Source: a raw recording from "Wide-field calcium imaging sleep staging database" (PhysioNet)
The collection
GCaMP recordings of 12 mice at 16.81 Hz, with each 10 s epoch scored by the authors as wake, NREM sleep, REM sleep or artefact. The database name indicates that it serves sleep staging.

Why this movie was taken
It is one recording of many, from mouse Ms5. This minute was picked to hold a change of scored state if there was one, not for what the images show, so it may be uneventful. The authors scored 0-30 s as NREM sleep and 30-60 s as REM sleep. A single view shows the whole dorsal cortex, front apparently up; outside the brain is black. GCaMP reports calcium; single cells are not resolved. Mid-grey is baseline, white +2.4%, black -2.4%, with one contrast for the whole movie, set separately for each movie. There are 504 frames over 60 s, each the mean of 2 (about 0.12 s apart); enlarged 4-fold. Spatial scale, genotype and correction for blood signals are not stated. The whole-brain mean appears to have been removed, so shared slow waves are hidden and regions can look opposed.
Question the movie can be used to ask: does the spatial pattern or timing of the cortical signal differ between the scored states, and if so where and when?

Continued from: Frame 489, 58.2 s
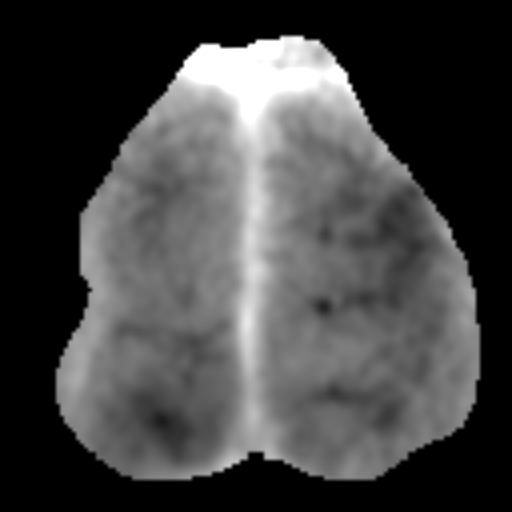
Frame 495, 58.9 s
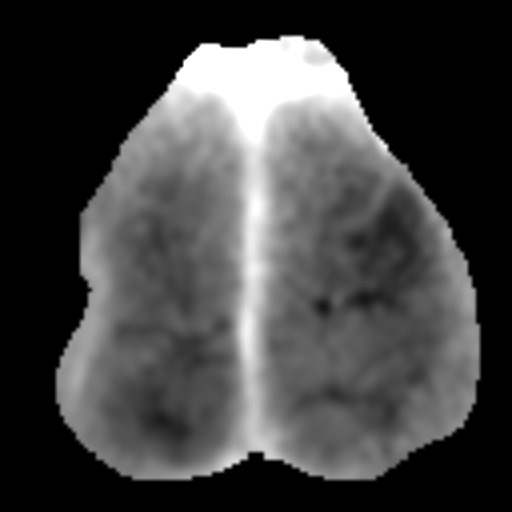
The front of the brain and the dorsal sinus keep rising in late scored REM. The midline strip dips at 58.3 s, recovers by 58.4 s and is strongest at 58.9 s, about 2.4% above flanking parietal cortex, while the saturated frontal wedge wavers, then widens and reaches farther back. The brief dips ride on this trend and do not explain it. Blood draining from the sinus and frontal veins, or a tissue shift at the start of an arousal, would fit; waking from sleep is known to constrict cortical arteries in mice [PMC9941497], but the score does not show waking here. A hidden brain-wide fall could also make the sinus look bright.

Somatosensory and anterolateral cortex are low on both sides, more deeply in one hemisphere, where somatosensory cortex reaches about -1.2%. Averaged over both sides, somatosensory cortex has fallen by about 1% since 56 s. The bright front and strip would lower the rest by no more than about 0.4% through mean removal, so most of this fall needs another cause. Mean removal also cannot sharpen the dark parietal streak or create the thin bright line beside the anterolateral low at 58.9 s. Such fine, opposite-signed lines suggest vessels changing or shifting. The visual low persists, still apparently separate.

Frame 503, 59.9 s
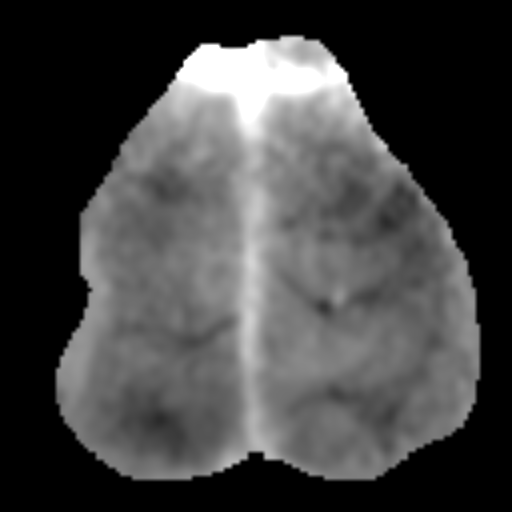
The dorsal sinus falls back from its peak in late scored REM but stays well above its surroundings, so the high at 58.9 s was one peak on a raised level. The midline strip dims by 59.3 s, partly recovers at 59.5-59.8 s and dims again at 59.9 s, while one side of the frontal margin retreats and returns in step. With dips since 57.1 s spaced anywhere from a quarter of a second to one second, this is an irregular flicker rather than a clear breathing rhythm. The frontal wedge stays saturated, so a slower venous or mechanical change persists beneath.

Somatosensory cortex becomes shallower on both sides as the strip dims, the same opposed movement seen in NREM, and partly a result of mean removal. Oblique lines running toward the midline stay sharp, and a bright spot forms beside the recurring dark patch, in the same place as at 24-25.5 s; that adjacent pair suggests slight vessel displacement.

The one-sided visual low persists. Overall, the later REM layout differs from NREM, but it developed well after 30 s, and blood or movement may explain much of it. No broad retrosplenial rise has marked REM.

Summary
Mouse dorsal cortex is a set of linked areas whose neurons and blood supply both change with sleep state. GCaMP brightens as firing admits calcium, but haemoglobin absorbs light, so this signal may mix the two. During scored NREM, somatosensory cortex mostly stayed below the brain-wide mean, more deeply in one hemisphere. It fluctuated over seconds on both sides: deep at 5 s, shallower at 10.9 s, deep at 18-20 s, just above the mean at 23 s and sinking again by 25.5 s. Medial motor cortex rose from about 25 s, before the scored boundary. The somatosensory low deepened from about 31 s, eased at 33.9 s and was broad on both sides at 36.0 s. Anterolateral cortex sank from about 36 s, and somatosensory cortex returned to the mean between 45 and 48 s. Posterolateral cortex was high from about 36 s, peaked near 50 s and faded, while one visual area sank. From 56.3 s the sinus and frontal margin brightened with irregular dips, then the front saturated while surface vessels sharpened, probably through blood, movement or early arousal.

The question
The movie answers this partly. The pattern does differ: the lopsided somatosensory low of NREM (0.0, 17.2, 25.5 s) gives way to anterolateral and one-sided visual lows late in REM (47.7, 55.3 s). However, nothing switches at 30 s. The NREM-like layout survives until about 45 s, and the late layout, building from about 36 s, replaces it by 48 s. The late layout is not clearly a REM signature: in another recording of this mouse, anterolateral cortex was strongly low in epochs scored awake, and its REM epochs did not match this layout. That recording also showed a broad retrosplenial high in scored wake, so this view can reveal one; none appeared here in REM, unlike the occipital and retrosplenial activation reported elsewhere [PMC9653484]. Slow fluctuations occur in both states. Mean removal hides shared slow waves, blood correction is unknown, and one transition cannot separate state from drift.

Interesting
First, one visual area sinks gradually, steadily below the mean from about 41 s to near the end, while its counterpart changes less. This could be local vasodilation or uneven REM activity. I am confident of the asymmetry, but not its cause. Haemoglobin reflectance imaging, bilateral electrodes and repeated REM episodes would test it.

Second, somatosensory cortex moves opposite to the frontal midline over the sinus in NREM and REM alike (correlation about -0.8 to -0.9 within each state). The bright veins are too small to cause much of this through the mean. A vascular or arousal rhythm could, but so could a brain-wide signal hidden by mean removal, which would invert tissue that does not share it. The same opposition appears in this mouse's other recordings, including at a scored wake-to-NREM change. Confidence is high for the opposition and low for its source. Data before mean removal, reflectance and pupil tracking could separate these.

Third, the sinus and the rostral rhinal veins at its front form a T that is low at 23-24 s and high at 57-58 s. A bright spot beside the recurring dark patch at 24-25.5 s returns at 59.9 s, suggesting displacement. The late flicker is too irregular to call breathing, while a weak, very steady 3.1 per second oscillation throughout may be instrumental. Respiration, muscle recording and a calcium-insensitive GFP control would test this.

